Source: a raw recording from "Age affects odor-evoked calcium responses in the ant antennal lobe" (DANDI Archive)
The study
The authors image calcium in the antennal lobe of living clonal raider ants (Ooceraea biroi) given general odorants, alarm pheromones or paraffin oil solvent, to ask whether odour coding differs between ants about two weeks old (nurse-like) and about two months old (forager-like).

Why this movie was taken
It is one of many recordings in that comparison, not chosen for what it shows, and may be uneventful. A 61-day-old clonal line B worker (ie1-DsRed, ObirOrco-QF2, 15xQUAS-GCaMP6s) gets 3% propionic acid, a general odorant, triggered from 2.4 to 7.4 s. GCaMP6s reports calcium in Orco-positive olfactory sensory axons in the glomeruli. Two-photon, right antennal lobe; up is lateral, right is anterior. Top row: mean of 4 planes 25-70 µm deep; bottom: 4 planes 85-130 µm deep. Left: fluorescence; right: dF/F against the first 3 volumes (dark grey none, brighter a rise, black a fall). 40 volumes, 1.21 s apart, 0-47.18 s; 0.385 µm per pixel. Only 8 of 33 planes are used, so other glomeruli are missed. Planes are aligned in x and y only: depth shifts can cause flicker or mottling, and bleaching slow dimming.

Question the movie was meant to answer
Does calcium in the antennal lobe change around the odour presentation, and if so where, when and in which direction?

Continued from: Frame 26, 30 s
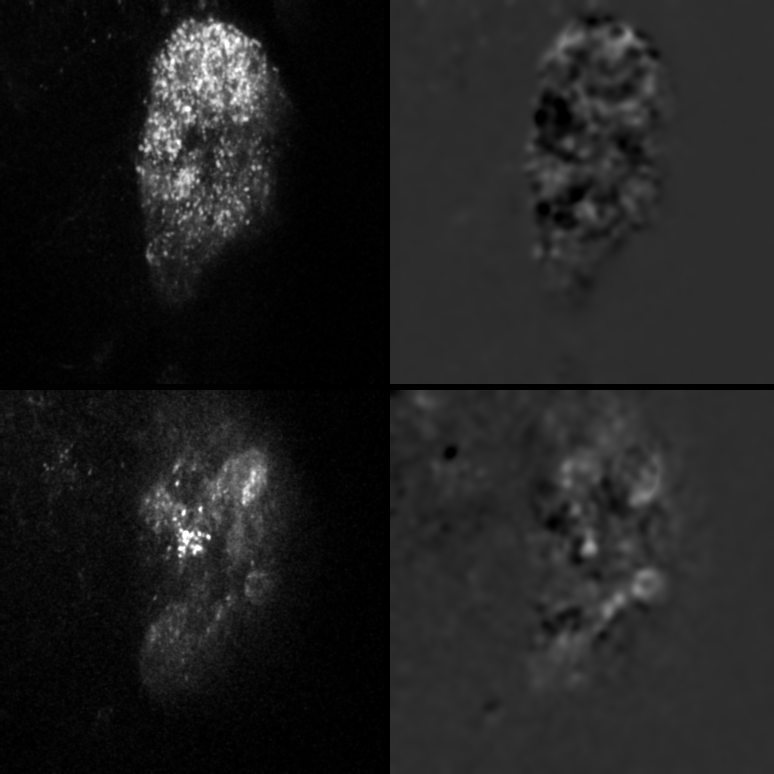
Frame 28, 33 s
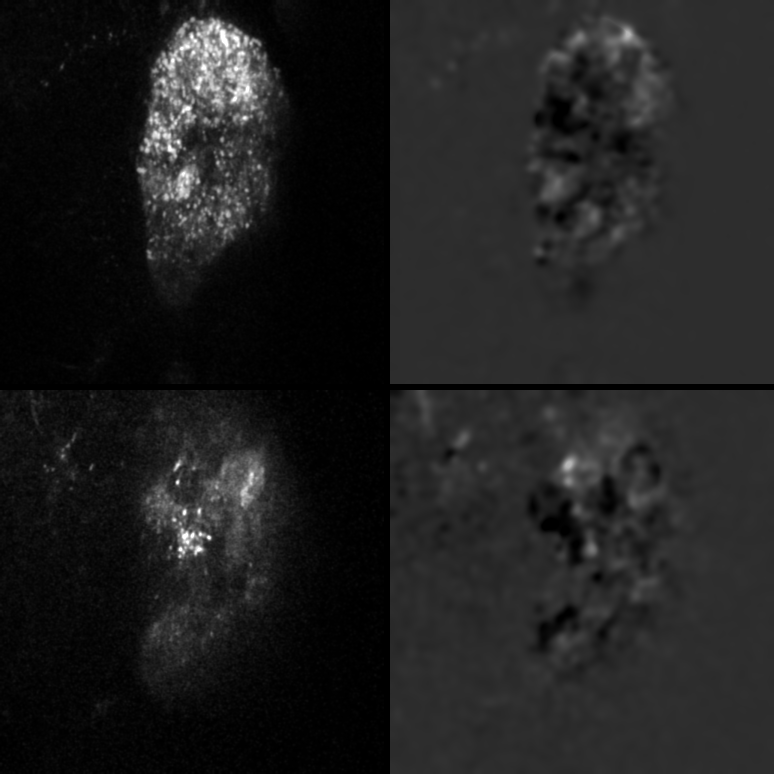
The deep lobe probably drifts back toward its other depth in two steps, about 24-26 s after the propionic acid pulse. At 31 s the ringed terminal field, the line of probable axons and the anterior-lateral patch all fade, while the lateral spot is still dim. Only at 33 s does that spot brighten, as sharply outlined fibres appear and the dark tissue medial to it spreads. An intermediate volume suggests graded movement through depth, not an abrupt switch. The anterior-lateral glomerulus also exchanges its bright rim for a dark one, as expected if its cut outline has shrunk or shifted; odour-driven suppression should dim its terminals more evenly.

This fifth rise of the lateral spot comes only about 4 s after the fourth, so the 7-9 s rhythm I suggested does not hold. In the shallow lobe, the compact patch sharpens and brightens and the anterolateral margin rises, while the posterior patch stays dark. Spontaneous axon activity cannot be excluded, but nothing here is tied to the odour.

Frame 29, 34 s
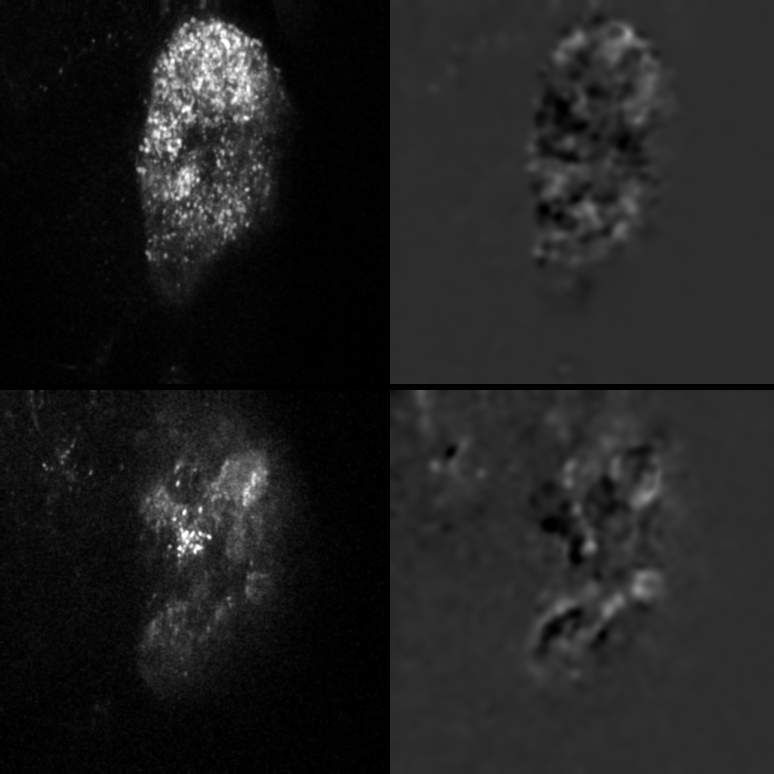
The deep lobe probably swings back within one volume to the depth that brings the ringed terminal field into section, about 27 s after the propionic acid pulse. The ring and the line of probable axons beside it return together, while the lateral spot loses most of its brightness and its fibres blur. Like the one-volume swing at 30 s, this is fast for the decay of strong GCaMP6s signals, so displacement remains likelier than calcium.

The medial glomerulus now shows how edges can mimic activity: its lateral margin brightens as a thin rim outside a dark band, rather than rising evenly as at 28 and 30 s. The anterior-lateral glomerulus instead brightens anteromedially and darkens laterally. Such unlike shifts suggest tilt or deformation as well as depth change, which alignment in x and y cannot remove.

In the shallow lobe, the compact patch blurs and anteromedial terminals brighten patchily, without outlining a glomerulus. The posterior patch stays dark and unresolved.

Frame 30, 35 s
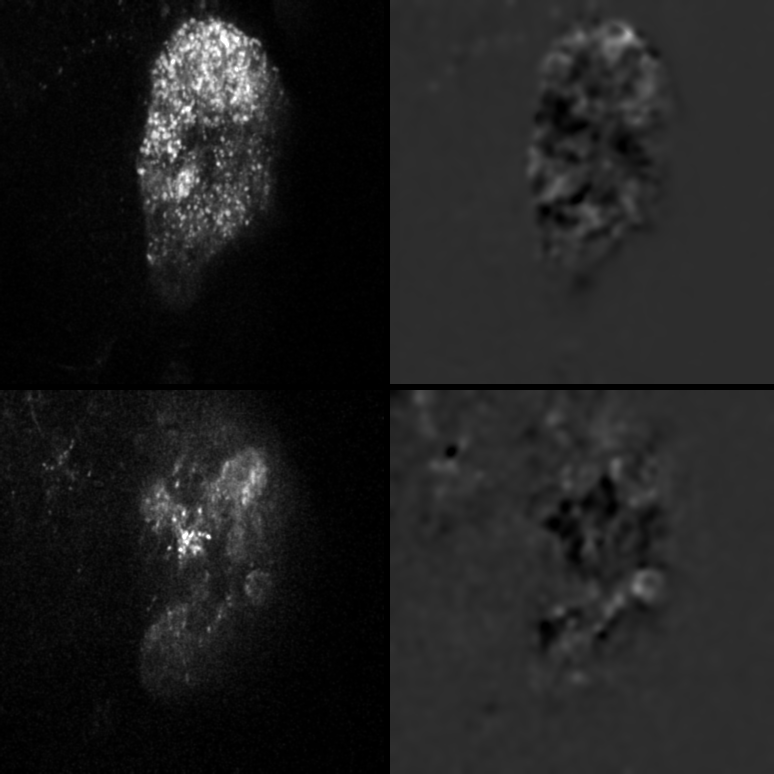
The deep lobe probably shifts again about 28 s after the propionic acid pulse, without swinging back to the depth that shows the lateral fibres. The ringed terminal field loses roughly a third of its rise as its centre becomes more distinct, the probable axons beside it fall to about half, and the lateral spot fades to near baseline. The medial glomerulus loses the bright lateral rim and most of the dark band beside it within one volume, becoming smoother and rounder in resting fluorescence. That supports reading the rim as a displaced edge, since strong calcium signals should fade more gradually.

The anterior-lateral glomerulus also loses its bright anteromedial rim, and darkness spreads around the central cluster, as it did at 21 s. The ring was almost gone then, so my two-depth picture is too simple; the tissue probably also tilts or deforms. Local calcium loss near the cluster is not excluded, but it outlines no single glomerulus.

In the shallow lobe, the anteromedial terminals lose their patchy rise, arguing against a sustained response; the posterior patch stays dark.

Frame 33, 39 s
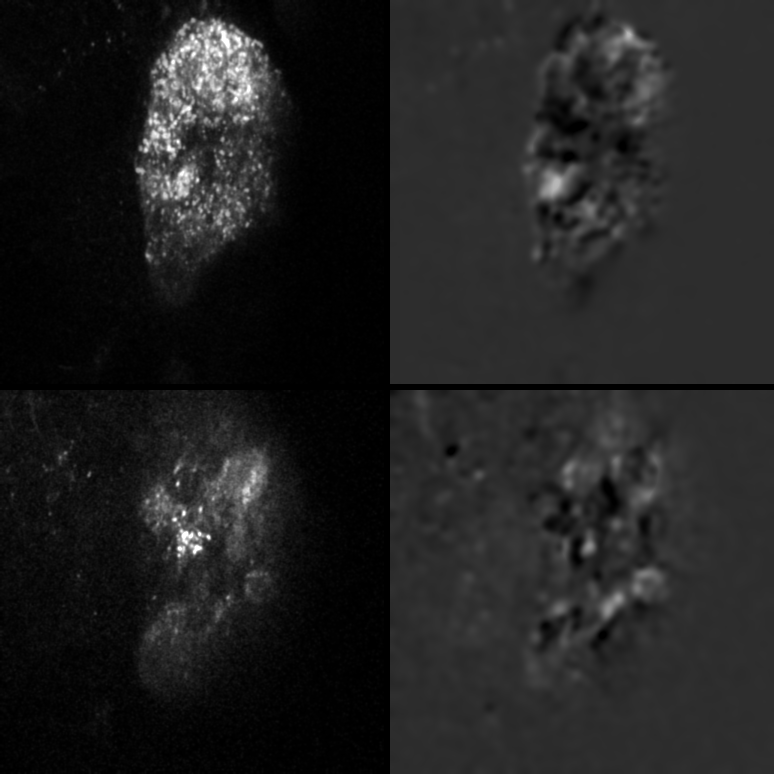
A compact group of posterior shallow terminals brightens sharply within one volume, about 31 s after the propionic acid pulse ended, perhaps as calcium enters one small glomerulus. These are the dim terminals just posterior to the brightest resting patch. They had stood about 10-40% above baseline since 16 s, sagged below 10% at 36 s, and now jump from about 20% to 60% across a field some 8 µm wide. Spontaneous firing or a very late effect of the odour could do this. Displacement also contributes somewhere in the shallow lobe, since the anterior margin brightens and the posterior dark patch partly recovers in the same volume. But the rest of the lobe shows no comparable jump, and the dark flank on the patch's anterior side, present since about 11 s, does not deepen. Calcium is therefore at least as likely as refocusing.

The deep lobe changes more slowly. The ringed terminal field and the probable axons beside it stay bright, while the anterior-lateral glomerulus regains a bright rim around a darker centre. Terminals near the lateral spot also brighten gradually from 36 s. The ring and lateral region usually alternated, so their joint brightness further weakens my two-depth picture and suggests tilt or deformation. Neither depth shows an odour-locked response.

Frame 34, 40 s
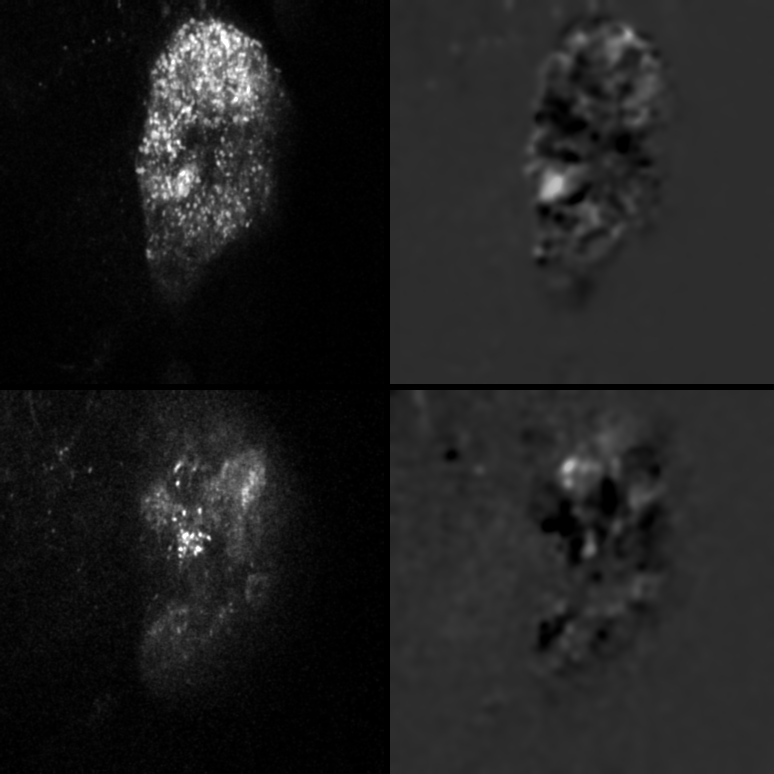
The deep lobe probably swings back to the depth that brings the lateral fibres into section, about 33 s after the propionic acid pulse. Within one volume the ringed terminal field and the probable axons beside it lose most of their rise, the anterior-lateral glomerulus exchanges much of its bright rim for darkness, and the lateral spot brightens as its fibres sharpen and the dark tissue medial to it spreads. This restores the exchange that broke down at 39 s, so that volume may have caught the tissue partway through the swing.

The compact shallow terminals stay bright, now about 70% above baseline, through a change that reorganises the deep lobe. Their dark anterior flank long predates this rise, so it does not mark the jump as displacement. They also rose with the lateral spot at 23 and 33 s, but stayed raised from 25 to 28 s while that spot was dim, so a movement shared with the deep lobe explains little of their behaviour. Sustained calcium entry in one small glomerulus and a local shift confined to this corner of the lobe both remain possible. The posterior shallow patch stays dark.

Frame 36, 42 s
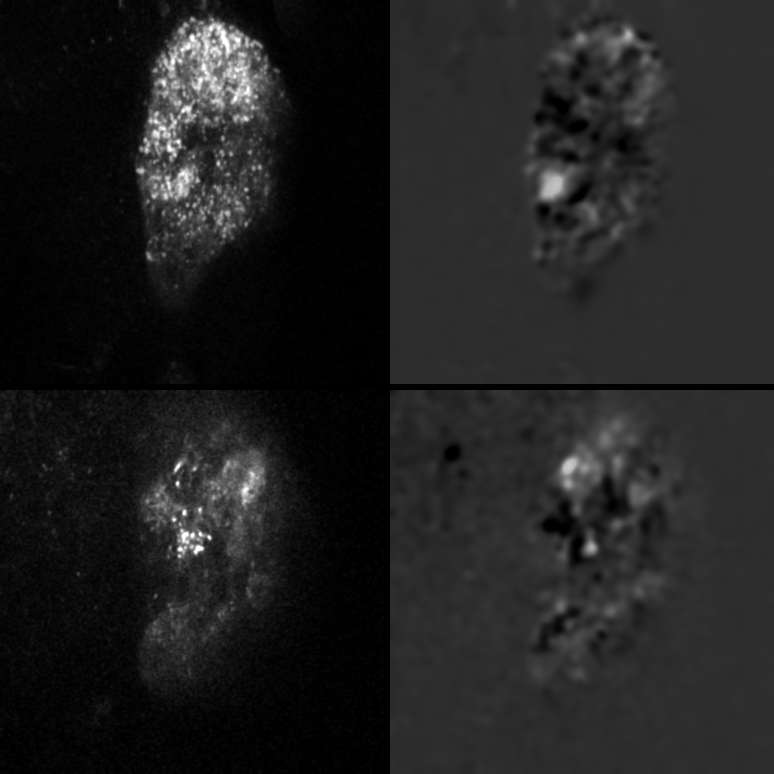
The deep lobe probably makes a small back-and-forth shift about 34-35 s after the propionic acid pulse. At 41 s the lateral spot and the central cluster's bright point dip, while darkness spreads around the cluster and at the medial glomerulus. By 42 s these changes reverse: the lateral fibres become brighter and crisper, the ringed terminal field loses its outline, and the medial terminals smooth out with a faint, patchy rise. A shared dip and rebound fits movement better than separate calcium events. The additional brightening just anterolateral to the lateral spot is diffuse and does not outline a glomerulus.

The compact shallow terminals have now stayed bright for four volumes, reaching about 80% above baseline without the steady fade expected after one brief calcium event. They dip slightly at 41 s as the deep lobe does, so movement modulates them. But the deep changes reverse within a volume or two while this rise persists at the same place and size, which suits sustained firing in one small glomerulus or a lasting shift limited to that spot. Other shallow terminals barely change.

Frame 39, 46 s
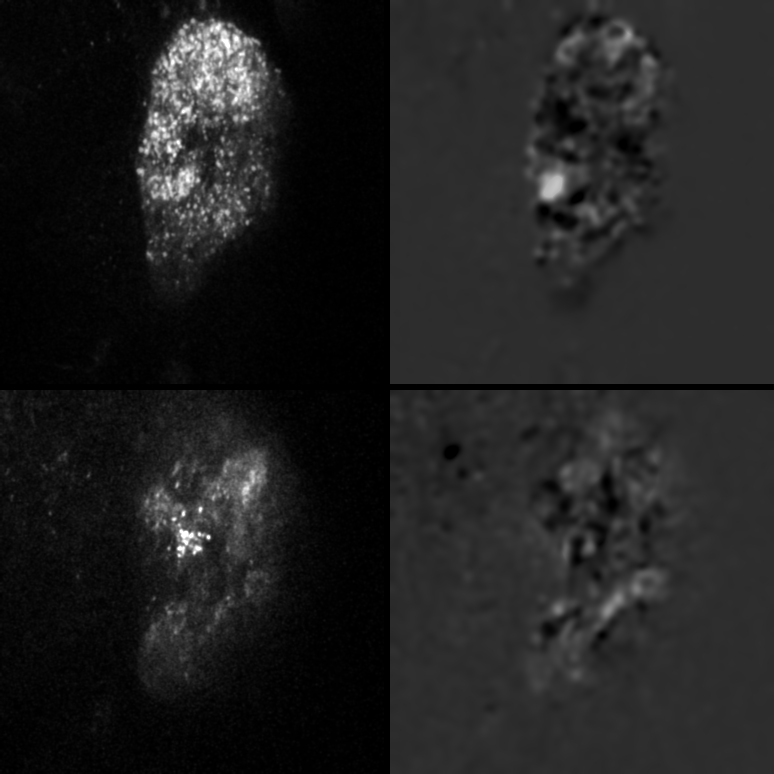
The deep lobe probably swings back to the depth that brings the ringed terminal field into section, this time gradually, about 36-39 s after the propionic acid pulse. The line of probable axons strengthens from 44 s and the ring mainly at 46 s, while the lateral spot first climbs to its highest level so far at 44 s, then weakens at 45 s and is reduced to a faint rounded field by 46 s as its fibres blur. Darkness around the central cluster spreads at 45 s and then shrinks, so the lobe again passes through an intermediate state, as expected from graded movement.

The compact shallow terminals stay bright into a seventh volume, level near 80% above baseline at 44 and 45 s and a little higher at 46 s, while the lateral spot goes from its brightest to almost nothing. Their signal is therefore not driven by the movement that alternates the deep structures. Sustained calcium entry in one small glomerulus gains some support, though slow local displacement is not excluded. Since the strong rise began more than 30 s after the pulse, it is poor evidence for a prompt odour response.

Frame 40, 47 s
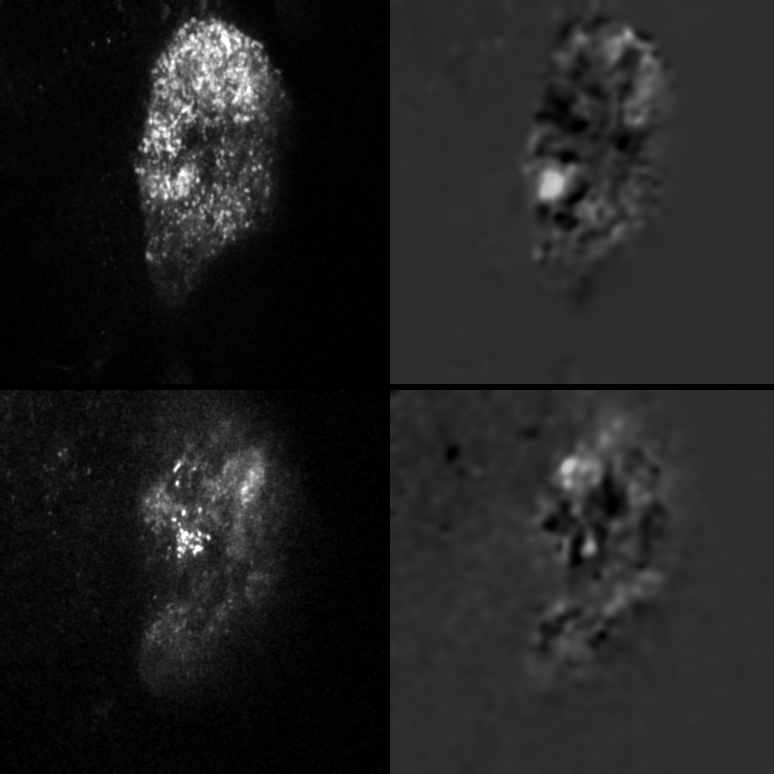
The deep lobe probably swings back, within this last volume and about 40 s after the propionic acid pulse, to the depth that brings the lateral fibres into section. Those fibres reappear as short, sharp segments and the lateral spot brightens, most at its posterior edge where they lie, while the ringed terminal field blurs and the line of probable axons beside it weakens. A haze anterolateral to the spot also brightens, as at 42 s. This exchange has recurred through the recording, so displacement remains likelier than calcium.

The compact shallow terminals end at their brightest, about double their resting fluorescence, after eight bright volumes. Movement shared with the rest of the shallow lobe would account for a rise of only about 15-35%, against the 60-100% seen since 39 s, so sustained calcium entry in one small glomerulus is now a fair candidate. A shift confined to that spot cannot be excluded. The anterior shallow margin brightens without a glomerular outline.

Overall, no sampled Orco-positive terminals show a rise or fall convincingly tied to the odour. The deep medial rise at 7-10 s is the best-timed candidate but returns in part, without odour, later on. Weak responses hidden by movement, or responses in unsampled glomeruli, cannot be excluded.

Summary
Olfactory sensory axons carry odour information from the antenna into glomeruli, and GCaMP6s reports calcium in their Orco-positive terminals. At rest (0 s) these terminals form a dense, speckled shallow lobe and separate deep patches around a bright central cluster.

During the propionic acid pulse (2.4-7.4 s) no glomerulus brightened convincingly. A streaky deep medial rise (about 10% over the patch, 30-45% along fibres) appeared from 7 to 10 s, fell, partly rebounded and broke up by 13 s, unlike one decaying calcium transient.

From about 6 s to the end, the deep lobe showed recurring exchanges. Fibres at the lateral spot sharpened and brightened (6, 13, 22-24, 29, 33, 40-45, 47 s), often while a ringed terminal field faded; the ring was clear at 16, 25-28, 30 and 34-39 s. Tissue moving or tilting through the sampled depths explains this best. Shallow terminals darkened patchily by 15 s and largely recovered. A compact group of posterior shallow terminals rose modestly from 16 s (10-40%), sagged by 36 s, then jumped at 39 s and reached about 100% by 47 s.

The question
The movie answers this partly. Fluorescence changes, but no rise or fall of calcium can be tied convincingly to propionic acid. The deep lateral spot's brightening at 6 s vanished by 7 s and recurred long after odour. The medial rise (7-10 s) is the best-timed candidate. In two other recordings of this ant, the same region also brightened near the end of the pulse: at 7 s with propionic acid and most at 8 s with an alarm pheromone. Fibres posterior to the lobe brightened at about the same time in all three. The event may therefore be locked to the stimulus without being specific to this acid: a movement set off by odour or airflow, or a weak sensory response. In honeybees clean air alone activates glomeruli (PMC8691435). Similar medial patterns returned later without odour, which favours movement; solvent-only trials in this ant would decide. In the other propionic acid recording a small deep field near the central cluster brightened by about 80% at 7 s and stayed bright, but here that place stayed within about 5% of baseline during the pulse. A strong, widespread response in the sampled planes is unlikely; weak, movement-masked or unsampled responses, or modest suppression, remain possible.

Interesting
1. The compact shallow terminals, about 8 µm across, stayed bright for eight volumes (39-47 s), far above what movement shared with the rest of the shallow lobe predicts (15-35%). One small glomerulus may have sustained input, spontaneous or very delayed. The same place brightened, to over 100%, from about 12-20 s in the other propionic acid recording and not in the alarm pheromone one. Confidence in activity is low to moderate, because a similar slow drift pattern of the whole shallow lobe also recurs between the two propionic acid recordings. Repeated odour and no-odour trials, with a calcium-insensitive fluorophore in the same axons and three-dimensional registration, would separate these.

2. The deep rounded terminal field appears as a ring with a dim centre, also in resting fluorescence (35 s). Its sensory axons may end mainly in the outer glomerulus, as for some honeybee axons (PMC4148592). Confidence is moderate, since a single ring could reflect another structure. High-resolution stacks with synaptic and projection-neuron labels would test it.

3. The deep lobe changes repeatedly and irregularly, sometimes within one volume, while shallow terminals do not consistently follow. Muscle, gut or haemolymph movement may deform the brain unevenly, and the first large shift may be triggered by the stimulus. Confidence in movement is fairly high, in its source low. Faster volumes recorded with video of body movements, with and without airflow, and before and after muscle immobilisation, could identify it.

